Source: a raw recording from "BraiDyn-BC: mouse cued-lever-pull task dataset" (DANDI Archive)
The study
25 water-restricted, head-fixed mice trained for 15 sessions to pull a lever with the right forelimb within 1 s of a tone and hold it for water, while the dorsal cortex was imaged. The collection was made to relate cortex-wide activity to movement and to behavioural change during learning.

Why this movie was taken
It is one unselected excerpt from training day 9 (59 of 84 trials rewarded), male VGluT1-Cre::Ai162 mouse VG1-GC#51, 121 days old, awake. GCaMP6s in excitatory neurons reports population calcium through the intact skull. Left panel: blue-excited fluorescence, fixed contrast. Right panel: blue minus violet dF/F against each pixel's 25th percentile in the clip, -4.3% (black) to +20.6% (white); some vessel signal remains. Olfactory bulbs top, visual cortex bottom, left hemisphere left. 199 frames, 0-59.4 s, about 0.3 s each (9 raw frames averaged), so fast events blur; no spatial scale. Tones with successful pulls: 3.9, 22.9, 49.9 s; water: 4.4, 23.6, 50.5 s. Longest pulls: 4.1-7.8, 23.2-26.1, 50.1-53.4 s; shorter pulls without a listed tone occur between, e.g. 13.0, 17.0, 30.1, 40.8, 56.8 s. Licks accompany most pulls.

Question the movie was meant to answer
Does cortical activity change around tones, pulls, licks and water, and if so where, when, and how alike in the two hemispheres?

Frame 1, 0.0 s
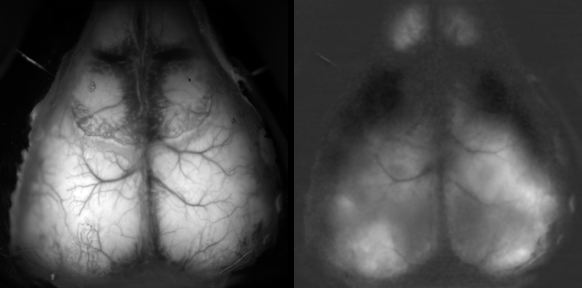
The dorsal cortex of an awake, trained mouse is already active before the first tone at 3.9 s, and the activity is patchy. Its excitatory (VGluT1) neurons carry GCaMP6s, which brightens when spiking and synaptic input raise calcium, so each spot reports thousands of cell bodies and processes pooled through bone. From front to back lie the olfactory bulbs, frontal and motor cortex, somatosensory cortex and visual cortex, and the midline sinus and branching veins shadow the tissue.

In other work, voluntary movement engages motor and somatosensory cortex, most strongly opposite the moving limb, so a right-forelimb pull might favour the left hemisphere. Licking tends to recruit both sides. The experiment asks how tone, pull and water shape these patterns.

For now, dF/F is high in posterior cortex on both sides, including visual areas, and in a broad band of the right hemisphere from somatosensory toward lateral cortex that is weaker on the left. The olfactory bulbs are also raised, while anterolateral frontal cortex sits at or below its clip baseline. This is probably spontaneous or arousal-related activity, perhaps with whisking or sniffing. One frame cannot tell whether it is rising or fading, and incomplete blood-signal correction may contribute.

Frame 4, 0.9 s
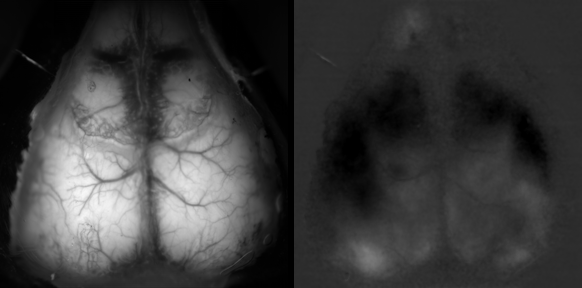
The cortex is leaving its active state: the earlier patches were the tail of a burst that began before the clip, and both hemispheres quiet within 0.9 s, well before the 3.9 s tone. The order differs by region. The right somatosensory-to-lateral band already weakens by 0.3 s, whereas the posterior visual patches hold, the right one even brightening slightly, before falling by 0.6 s. The olfactory bulbs also hold and then drop, the left more slowly. By 0.9 s the left posterolateral visual patch is the clearest remnant.

GCaMP6s itself takes several hundred milliseconds to decay, so firing probably fell sharply, and the visible fade is partly the sensor unbinding calcium. Frontal and lateral cortex sink below their clip baseline on both sides, further back on the left. This near-symmetric drop suggests a shared brain-state change, perhaps the end of a bout of whisking or sniffing, although imperfect blood correction could deepen it.

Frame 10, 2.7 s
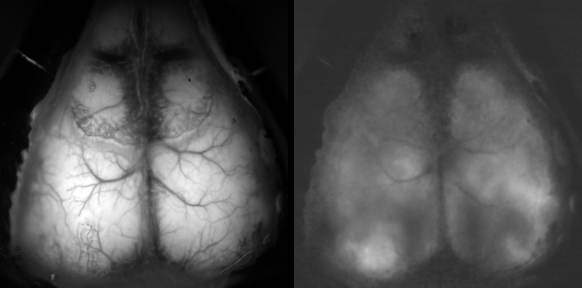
A new cortex-wide activation builds more than a second before the 3.9 s tone, so the tone cannot have caused it. The lull first shifts place: by 1.5 s frontal cortex recovers and a left lateral somatosensory patch rises modestly, while the olfactory bulbs and then lateral visual cortex fall below baseline on both sides until about 2.1 s. Frontal cortex, probably motor areas, then rises bilaterally at 2.1 s, most of the dorsal cortex joins by 2.4 s, and by 2.7 s the strongest activity lies farther back as the frontal signal eases.

This front-to-back order would suit a small movement followed by sensory feedback, or a spontaneous arousal wave. No pull or lick is recorded before 4.0 s, and body movement stays below the session average, so this is not a pull; whisking is unmeasured. The onset is nearly symmetric, but the later peaks are not: a left medial patch, probably hindlimb or trunk somatosensory cortex, and left posterolateral visual cortex stand out, against a lateral band on the right. The medial patch's right counterpart is only slightly weaker.

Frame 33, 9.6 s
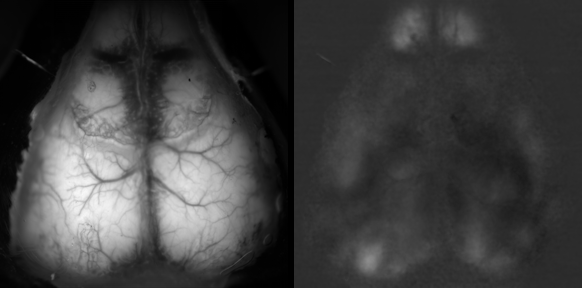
The first rewarded pull drives a sequence through the cortex, and it starts from quiet: the pre-tone wave has mostly gone by 3.9 s, leaving a right posterolateral visual patch. By 5.1 s, frontal-motor and anterior somatosensory cortex are strongly active on both sides. The left is brighter, in what is probably forelimb cortex, as expected for a right-limb pull. Tone, pull, water and licking fall too close together to separate, and licking may supply much of the bilateral part.

While the lever is held, frontal activity fades by 6.0 s, but the paired medial somatosensory patches persist. The left peaks again near 7.2 s, suggesting sustained posture or limb feedback. After release at 7.8 s, frontal cortex falls below baseline while posterolateral cortex rises, and by 9.6 s most cortex is quiet. The olfactory bulbs start below baseline at 4.8 s, climb from about 6.6 s while the lever is still held, and peak at 8.4 s, just after release, perhaps as breathing or sniffing changes. The midline sinus brightens only during the pull, so residual blood or motion signal contributes there.

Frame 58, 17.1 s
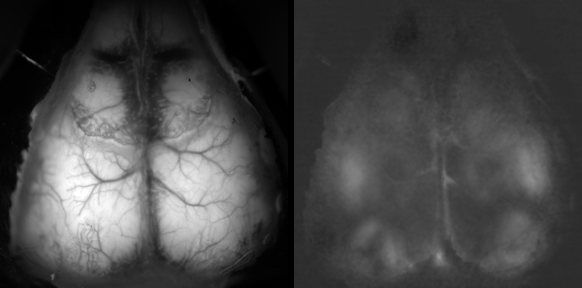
Between tones, the cortex keeps switching between widespread activity and quiet, mostly around short untoned pulls, so this cycling needs neither a tone nor water. Central and lateral cortex rise on both sides by 10.5-10.8 s, just after a brief pull at 10.3 s, quiet by 12.0 s, and are broadly active again, frontal cortex included, at 13.2 s, just after the 13.0 s pull. Probable forelimb cortex is then stronger on the left at 13.8 s (about 13% against 9%), as in the first pull. By 14.7 s activity favours somatosensory and posterior cortex while lateral frontal areas sink, and by 15.9 s posterior cortex is below baseline, deepest in left visual cortex.

Paired lateral somatosensory patches, probably whisker or orofacial, return by 16.8 s, before the 17.0 s pull, and weaker visual patches join at 17.1 s. Whisker or facial movement may therefore lead this pull, which begins without a left bias.

The sinus edges light up within about 0.3 s of the 13.0 and 17.0 s pulls, too fast for a typical blood-flow response, so brain motion is likelier. The bulbs brighten after the earlier pulls, at 10.8 and 15.0 s; their left-sided dip begins by 16.8 s, before the next pull, so it may follow breathing.

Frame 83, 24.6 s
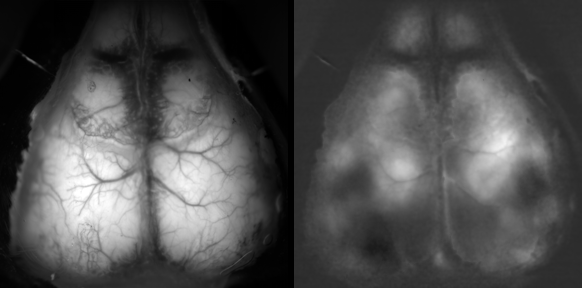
The second rewarded pull arrives in a cortex already split into opposing regions. After the 17.0 s pull, activity spreads through somatosensory and posterior cortex by 18.3 s, then frontal cortex sinks below baseline at 19.5 s, deeper on the left, while the olfactory bulbs brighten. By 21.0 s this reverses: frontal-motor areas are active on both sides and medial somatosensory cortex is suppressed, a contrast still strong at 22.2 s. The frontal rise precedes the 22.9 s tone, while the animal is nearly still and neither pulls nor licks, so it may be anticipation or spontaneous state, and blood signal may deepen the dark patches.

Posterolateral patches are clear on both sides by 22.8 s, stronger on the left, so the 23.2 s pull does not start them. At 23.4 s, just after pull onset, the medial patches are recovering. By 24.6 s they are bright, consistent with limb and body feedback, though water and licking now overlap. This time right somatosensory cortex is stronger, extending into probable forelimb cortex, so the first pull's left bias is not a reliable signature of right-limb movement.

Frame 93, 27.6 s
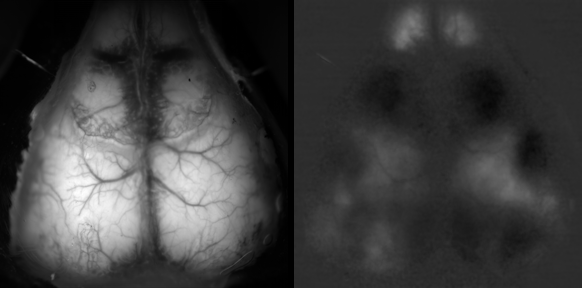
The cortex repeats the core of the first rewarded pull: sustained somatosensory activity during the hold, then a frontal drop and a further olfactory bulb rise after release. From 24.6 to 26.1 s frontal-motor activity fades while the paired medial somatosensory patches stay strong, again suggesting limb and postural feedback, although licking and water may add to it. Just lateral to them, probable whisker cortex stays low on both sides.

By 26.7 s, after release at 26.1 s, those low areas fill in and the bulbs, already raised through the hold, brighten further, the left more. Activity extends into right posterolateral cortex, strongest at 26.7-27.0 s, with only a weaker, diffuse rise on the left. Resumed whisking and sniffing would fit, but neither is measured here.

By 27.6 s both lateral frontal areas are below baseline and somatosensory activity has sharply weakened. The repeat links this sequence to the end of a held pull, yet frontal lows also occurred at 19.5 s, so it is not specific to reward. Sinus brightness fades around release, supporting motion.

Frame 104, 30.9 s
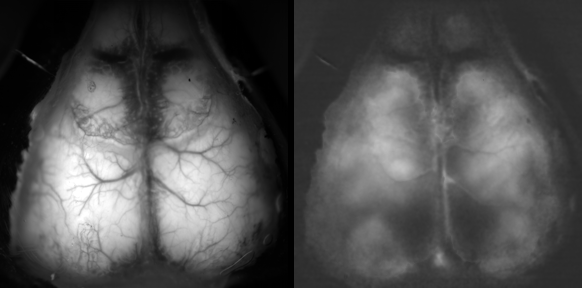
The cortex falls into another deep, shared quiet, slightly shallower than at 20.1 s, then re-engages from the front just before an untoned pull at 30.1 s. Somatosensory activity and then the olfactory bulb signal fade after 27.6 s, and by 28.8 s most central and posterior cortex is at or below baseline on both sides, apart from small visual remnants. Anterolateral frontal cortex recovers first, clearly by 29.1 s and on both sides. This would suit movement preparation, perhaps for pulling or for the licks that begin at 30.0 s, though a spontaneous upswing is possible. A left lateral patch, probably whisker cortex, also brightens by 29.7 s without an equal right partner.

At 30.3 s frontal and lateral cortex rise abruptly on both sides, as the sinus edges light up, again fitting motion. By 30.9 s medial somatosensory cortex has joined, with a bright focus on the left, and posterolateral visual cortex follows, while cortex beside the posterior midline stays relatively low. This order fits motor drive followed by limb feedback. The medial left bias, as in the first pull, needs neither tone nor water, but it varies between pulls.

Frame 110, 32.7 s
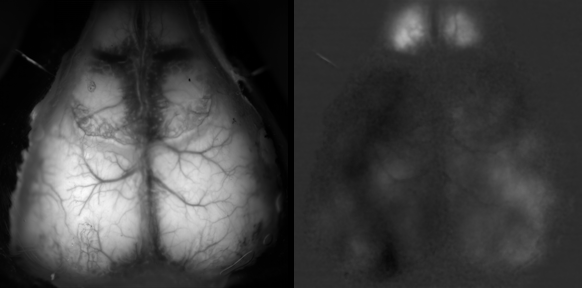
The cortex shuts down after the 30.1 s pull as the olfactory bulbs switch on. This untoned pull shows the same late sequence as the rewarded ones, so neither tone nor water is needed, although licking may contribute. Frontal-motor activity wanes on both sides from 31.2 s, and the sinus brightness has mostly gone by 31.8 s, suggesting that movement has ended. The bulbs rise at 31.5 s, are bright from 31.8 s, and remain so at 32.7 s, left more than right. Mitral and tufted cells, or VGluT1-positive feedback axons, responding to resumed sniffing would fit.

The shutdown is lopsided. Left posterolateral visual cortex brightens briefly at 31.8 s, then drops. By 32.4 s left frontal cortex and a left medial visual spot are below baseline, while right lateral somatosensory cortex, probably whisker-related, outlasts the rest. A similar right bias near 27.0 s suggests asymmetric whisking or posture. Delayed blood inflow, imperfectly corrected, could deepen the left-sided lows.

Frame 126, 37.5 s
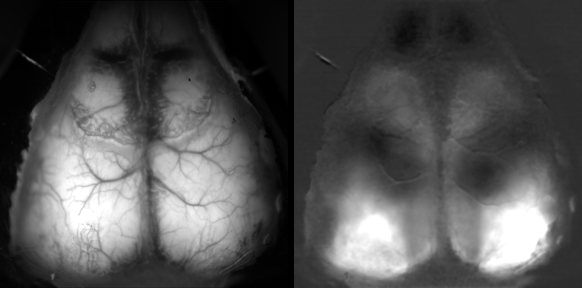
Visual cortex erupts on both sides at once, the strongest activation so far. Before it, frontal and lateral areas rise twice on both sides: weakly near 34.2 s, with no listed pull, and more strongly at 35.7 s, just after a brief pull with licks at 35.4 s. Visual areas stay mostly low, especially on the left. The olfactory bulbs fade overall, the left lasting longer, but rise again briefly at 34.8 s, after the first wave.

From below baseline at 36.6 s, visual cortex brightens by 37.2 s and reaches the top of the display by 37.5 s, and the raw GCaMP6s fluorescence brightens there too. Frontal and midline posterior (probably retrosplenial) cortex rise more modestly, medial somatosensory patches stay near baseline and the bulbs fall below it.

A pull is recorded from 37.5 s and a lick at 37.6 s, but the visual rise begins earlier, so limb feedback cannot have started it. Shared visual input, such as eye opening or a gaze shift, would suit the symmetry, as would an arousal burst; the eyes are unseen. Similar paired visual bursts recur in this mouse at rest without any pull. Sharp vessel edges fit brain motion at pull onset, but motion would not produce these broad, area-shaped patches.

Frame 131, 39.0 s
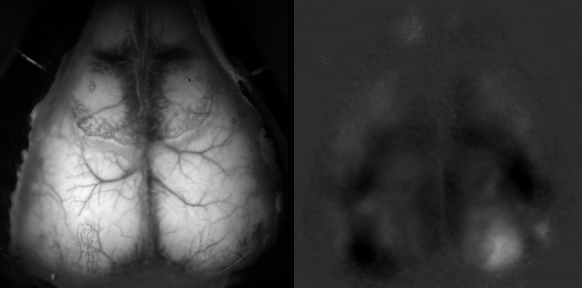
The visual burst gives way to a wider cortical wave during the 37.5-38.1 s pull, and then to a lopsided shutdown. By 37.8 s visual cortex has dimmed sharply, the left more, while frontal-motor cortex strengthens on both sides. By 38.1 s lateral somatosensory cortex has joined, and the left medial patch is brighter than its right counterpart. This order suits visual or arousal drive followed by pulling and its feedback. The left visual signal halves within 0.3 s, fast for GCaMP6s, so brief motion at pull onset may have inflated the 37.5 s peak.

The olfactory bulbs flip from low to raised by 38.4 s, just after release and as frontal activity wanes, the order seen after longer pulls, although this rise is small. A medial strip of left visual cortex re-brightens at 38.4 s, then collapses. By 39.0 s left posterolateral visual cortex and probable whisker cortex on both sides are below baseline, but a right visual focus persists. Shared visual input alone cannot explain this split; imperfectly corrected blood inflow might deepen the left low.

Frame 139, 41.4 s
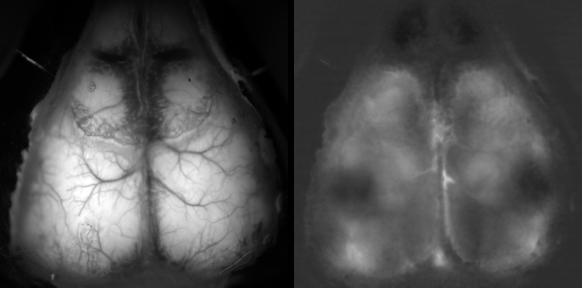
The cortex switches between two opposed modes: a visual-midline burst, then the pull pattern. The shutdown deepens at 39.3 s, lower than at 28.8 s, and the right visual focus fades. By 39.9 s visual, probable retrosplenial and medial frontal cortex are active on both sides, while somatosensory cortex and the olfactory bulbs are low. This resembles 37.5 s, but the midline sinus stays dark, so the pattern does not depend on the motion signal suspected there. The brightest visual focus is now on the left, which was deeply low at 39.3 s. Arousal or visual input could drive the burst; the side switch is unexplained.

By 40.5 s activity has largely faded, leaving mainly left visual cortex. After the 40.8 s pull begins, frontal-motor and medial somatosensory cortex are active by 41.1 s, nearly symmetrically, and the sinus lights up. Probable whisker cortex stays low on both sides, as in the second rewarded hold, and posterolateral visual patches strengthen by 41.4 s. This again suits motor drive with limb feedback, without a tone or a left bias.

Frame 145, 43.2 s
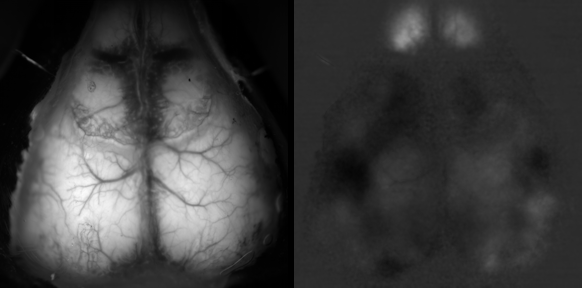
The cortex ends this untoned pull with its familiar sequence: frontal activity drops out first, somatosensory cortex lingers, and the olfactory bulbs switch on. Frontal-motor and medial somatosensory cortex strengthen until 41.7 s, while the sinus signal is already fading, so the activity is not simply motion. The bulbs turn from their low at 41.7 s to clearly raised by 42.3 s, while right somatosensory cortex is still strong, so they do not wait for the cortex to go quiet.

By 42.3 s the stronger side is the right, reaching forward into probable forelimb cortex on the same side as the pulling limb. Left-paw or trunk support could explain that, but is unseen. Frontal cortex is below baseline by 42.9 s, and a right posterolateral remnant persists at 43.2 s.

Probable whisker cortex never fills in, and ends lowest on the left. This weakens my pairing of resumed whisking with sniffing at 26.7 s: the bulb rise can occur without it.

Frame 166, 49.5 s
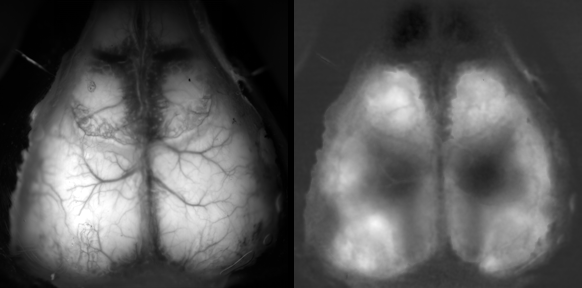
Visual cortex erupts on both sides at 49.2 s, 0.7 s before the third tone, and frontal-motor and lateral cortex join at 49.5 s, so neither that tone nor the 50.1 s pull can have caused this state. The visual burst appears within 0.3 s and is stronger on the left (about 20% against 15%). By 49.5 s it is already dimming, left frontal and visual foci are strongest, the paired medial somatosensory patches stay near baseline, lowest on the right, and the olfactory bulbs are low. Visual cortex leading frontal cortex repeats 37.5-37.8 s. Anticipation or arousal would suit it, but cortex was quiet before the first tone, so it is not required for a successful pull. The low limb areas suggest little limb feedback yet.

The cortex reaches it through more cycling: a deep low by 44.7 s, a moderate frontal and lateral wave at 45.3 s with the brief 45.1 s pull, then medial somatosensory remnants at 46.2 s, stronger on the right, while the bulbs stay raised from 45.6 s. This repeats the ending of longer pulls, without a recorded lick. Visual cortex is low on both sides at 47.4 s, and by 48.6 s only the left has recovered, foreshadowing its later lead.

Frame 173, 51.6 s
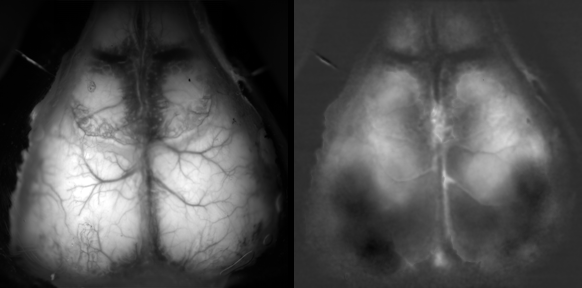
The cortex swaps its pre-tone pattern for the held-pull pattern. Visual cortex has already been dimming on both sides by 49.5 s, before the 49.9 s tone, so the tone did not end that state. At pull onset (50.1 s) left frontal and left lateral somatosensory foci outlast the rest, and the medial limb areas start recovering from their low.

By 50.4 s the sinus lights up, again fitting motion, and anterior activity extends laterally on the right. Visual cortex brightens briefly on both sides at 50.7 s, then fades. By 51.0 s, after water at 50.5 s, the strongest signal is right anterolateral cortex, probably forelimb or orofacial, so licking or posture may contribute. The medial patches sharpen through 51.6 s, consistent with limb feedback, while probable whisker cortex on both sides and left visual cortex sink below baseline.

The lead thus moves from left to right within one pull. The olfactory bulbs also rise modestly by 51.3 s, during the hold, as in the earlier rewarded holds; motion may add to it.

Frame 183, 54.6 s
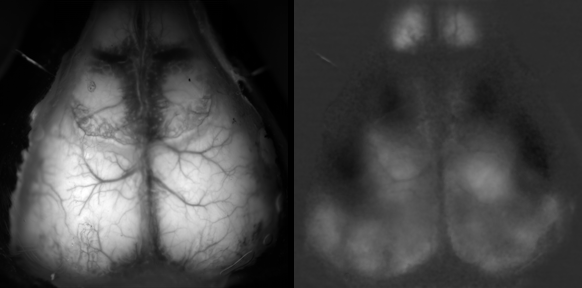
The third rewarded hold ends as the first two did: the cortex sustains somatosensory activity while the lever is held, then its frontal areas fall and the olfactory bulbs surge at release. From 51.6 to 52.5 s frontal-motor activity weakens on both sides, leaving compact medial somatosensory patches that strengthen again by 53.1 s. This fits continuing limb and postural load better than a brief response to tone or water, though licking may contribute.

Around release at 53.4 s the bulbs jump from modestly to strongly active. Their rise thus has two steps, a weak one during the hold and a steep one after it, perhaps as breathing or sniffing changes. The sinus signal vanishes in the same step, suggesting that the brain was held displaced during the pull. Probable whisker cortex partly fills in and posterolateral visual cortex brightens on both sides at 53.7 s.

By 54.6 s frontal and lateral cortex are below baseline on both sides, while the right medial patch outlasts the left, another late right bias.

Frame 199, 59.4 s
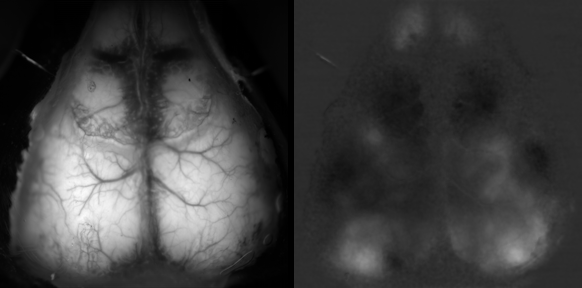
The cortex runs one last activation around the untoned pull at 56.8 s, out of a deep low at 55.5 s that spans frontal and lateral cortex and is larger on the right. By 56.1 s, before the pull, paired lateral patches, probably whisker or orofacial cortex, and weaker frontal patches have recovered on both sides, so facial movement or preparation may lead the limb.

At 57.0 s frontal-motor and somatosensory cortex are broadly active on both sides as the sinus lights up. They stay active at 57.9 s, when the sinus has faded and the olfactory bulbs have risen, so motion alone cannot explain the signal. Frontal cortex then drops, as before.

Visual cortex changes sides: left high and right low at 57.0 s, right stronger by 58.5 s, both active at 59.4 s. Across the clip, pulls thus share a bilateral sequence with a variable side bias, while tone and water show no separable response.

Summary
Excitatory neurons across the dorsal cortex of this awake mouse kept switching between broad activity, regional patterns and quiet, with GCaMP6s reporting pooled calcium. Activity at 0.0 s faded by 0.9 s, and a new wave rose at 2.1-2.7 s, before any tone, pull or lick.

All three rewarded pulls shared a core. Frontal-motor and somatosensory cortex were active around the pull (5.1, 24.6, 51.0 s), medial somatosensory patches persisted during the hold, and then frontal cortex fell as the olfactory bulbs, already rising during the hold, brightened further (8.4, 26.7, 53.4 s). This order suits motor drive followed by limb and postural feedback. Untoned pulls at 30.1, 40.8 and 56.8 s ran a similar sequence, with bright bulbs at 32.7 and 43.2 s, and brief pulls at 10.3, 35.4 and 45.1 s came with weaker waves.

Visual cortex burst on both sides at 37.5, 39.9 and 49.2 s, each time rising before a pull. Deep shared lows came at 20.1, 28.2, 39.3 and 44.7 s. At 59.4 s visual cortex was active on both sides while frontal areas were low.

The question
The movie answers partly. Activity clearly changes around pulls, mainly in frontal-motor and medial somatosensory cortex (5.1, 24.6, 41.1, 51.0 s), with frontal decline and a bulb rise late in or after pulls (8.4, 32.7, 43.2, 53.4 s). Forelimb and medial somatosensory activity follows measured body movement closely across the clip (correlation about 0.9 in 2 s steps), while bulb and visual activity hardly do (below 0.2). Hemispheres broadly match, but their balance varies: left-biased at 5.1 and 13.8 s, right-biased at 24.6 s, nearly symmetric at 41.1 s. A right-limb pull therefore has no reliable left signature here.

Tone, water and licking cannot be separated, because they fall within about half a second and strong activity preceded two tones (22.2, 49.2 s). In other work, cortical activity also changes seconds before self-initiated lever pulls (PMC9671502). In this mouse's later rest recording, short pulls without licks raised medial somatosensory cortex while frontal cortex stayed low or fell, so licking or task engagement probably supplies much of the frontal part. Three rewarded pulls, spontaneous cycling, motion at the sinus and residual blood signal limit the conclusion. Learning cannot be judged from one session.

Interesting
1. The olfactory bulbs brighten late in or after pulls, rewarded or not, sometimes while somatosensory cortex is still active (42.3 s), and weakly even after brief pulls (38.4, 45.6 s). Breathing or sniffing may change as effort ends; bulb output activity is modulated by breathing even without odour (PMC3610170). I am confident of the recurrence, but not of the cause, since a small rise also came without a listed pull (34.8 s). Recording respiration and blocking airflow would test it.

2. Frontal or visual activity sometimes coincides with low medial somatosensory activity (22.2, 37.5, 39.9, 49.5 s), then gives way to the pull pattern (24.6, 38.1, 41.1, 51.6 s). This may be an arousal or visual state that movement replaces. The visual bursts each preceded a pull, but three cases cannot show a link, and similar bursts recur in this mouse at rest without pulls. I am moderately sure of the opposition, less of its meaning. Pupil, eye and face video, with darkness trials, would help.

3. The stronger hemisphere can change within one pull: left at 50.1 s, right at 51.0 s, with right medial activity lasting longest at 54.6 s. Support by the other limbs could contribute. I have low confidence; paw-force sensors, muscle recordings and many aligned trials would test it.

